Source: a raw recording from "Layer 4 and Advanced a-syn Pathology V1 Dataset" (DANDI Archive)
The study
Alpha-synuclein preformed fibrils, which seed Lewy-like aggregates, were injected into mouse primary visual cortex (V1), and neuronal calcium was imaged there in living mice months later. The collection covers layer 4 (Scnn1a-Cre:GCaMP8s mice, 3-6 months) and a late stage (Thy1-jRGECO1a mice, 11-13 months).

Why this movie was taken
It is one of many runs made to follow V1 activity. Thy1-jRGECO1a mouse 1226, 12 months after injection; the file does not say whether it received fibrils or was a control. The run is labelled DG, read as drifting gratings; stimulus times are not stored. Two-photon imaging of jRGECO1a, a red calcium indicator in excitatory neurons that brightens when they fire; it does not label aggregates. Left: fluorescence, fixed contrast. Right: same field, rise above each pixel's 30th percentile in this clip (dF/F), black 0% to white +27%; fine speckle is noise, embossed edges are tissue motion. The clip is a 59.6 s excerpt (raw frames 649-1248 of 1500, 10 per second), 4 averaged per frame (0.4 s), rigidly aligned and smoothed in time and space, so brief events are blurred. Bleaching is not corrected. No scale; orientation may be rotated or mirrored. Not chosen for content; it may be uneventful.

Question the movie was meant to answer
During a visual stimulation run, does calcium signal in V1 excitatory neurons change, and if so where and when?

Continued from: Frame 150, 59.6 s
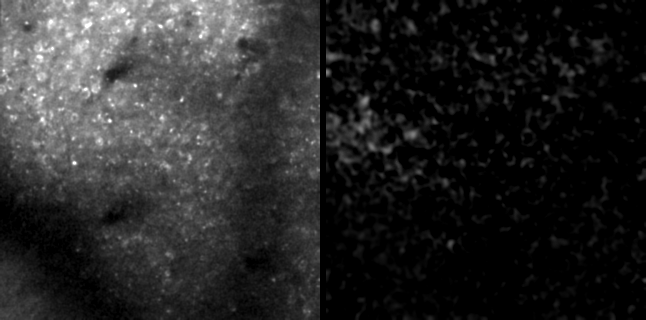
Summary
Excitatory V1 neurons fire spikes that admit calcium, jRGECO1a brightens, and extrusion returns it to baseline. Neuropil signal probably sums many dendrites and axons.

From near-quiet at 0.0 s, sparse cells fired in changing combinations, separated by lulls. One neuron near the top burst at 1.2-1.6 s and cleared within about a second. Wider bouts came near 7, 9.6-10, 12.8-13.6, 15 and 17 s, the one at 15 s being a tight upper-left cluster. One lower-field neuron fired repeatedly through the clip, with its largest responses near 12.8, 25, 41, 49.6 and 57.5 s (about 35-80% above its surroundings). Between 22 and 28 s focus was disturbed, so only the clearest somatic events there are secure.

Two upper-field somata rose together at 34.0 s but cleared at different times. Weaker bouts followed from 37.2 s, an upper-left and central group fired at 46.8 s, and activity moved between regions until only left-central remnants remained at 59.6 s. Cells shared bouts without firing in unison, consistent with common input and differing preferences, or spontaneous activity.

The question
Largely answered for whether, where and when; not for cause. Calcium clearly changes: compact somatic rises occur near 1.6, 17, 25, 34.0, 41 and 50 s, several with cytoplasm filling in in raw fluorescence. They are scattered, strongest in upper-left, central and lower-field cells, with margin and corner sources, and last from under one to a few seconds. Single somata rising in an otherwise dark field at 11.2-11.6, 36.8 and 52.8 s cannot be general brightening.

Neuropil moves by about 5% in either direction across the field. Outside 22-30 s, fine structure stays sharp and changes only about half as much as the mean, so brightness or focus can explain part of this but not all. Visually driven neuropil that is more reliable than nearby somata is known from mouse V1 (PMC5519560).

The field signal has its dominant rhythm at 4.0 s. That fits a repeating grating cycle, but without stimulus times or treatment this movie cannot prove that gratings caused it, measure tuning, or test an effect of fibrils.

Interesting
1. A 4 s rhythm. It holds about 28% of the power of the detrended field signal, and its size grows with tissue brightness, so stray light from a screen is unlikely. The lower-field neuron rises near one phase in 12 of 15 cycles, missing near 1, 29 and 33 s; other cells prefer other phases. Recordings from three other mice in the collection also peak at 4.0 s, which points to the shared stimulus schedule, but two other runs of this mouse do not clearly show it (one peaks at 2.0 s). High confidence in the rhythm, moderate in gratings as the cause. Test with stimulus, pupil and running records, plus grey-screen runs.

2. Right-to-left order. Neuropil on the left tends to follow the right by up to 0.4 s over the whole clip, and lingers there near 51, 55 and 59 s. This could mean regional input, retinotopy of a moving stimulus, or a spreading wave. Low to moderate confidence: frames are 0.4 s apart and blurred. Test with faster imaging, a calcium-insensitive reference fluorophore and widefield imaging.

3. Early starters. Single cells brighten before neuropil at 36.8 and 52.8 s, possibly from earlier or stronger input; they need not trigger the bout. Low to moderate confidence, since only a few onsets were seen. Test by comparing onset order across many trials, then stimulating these cells optogenetically.

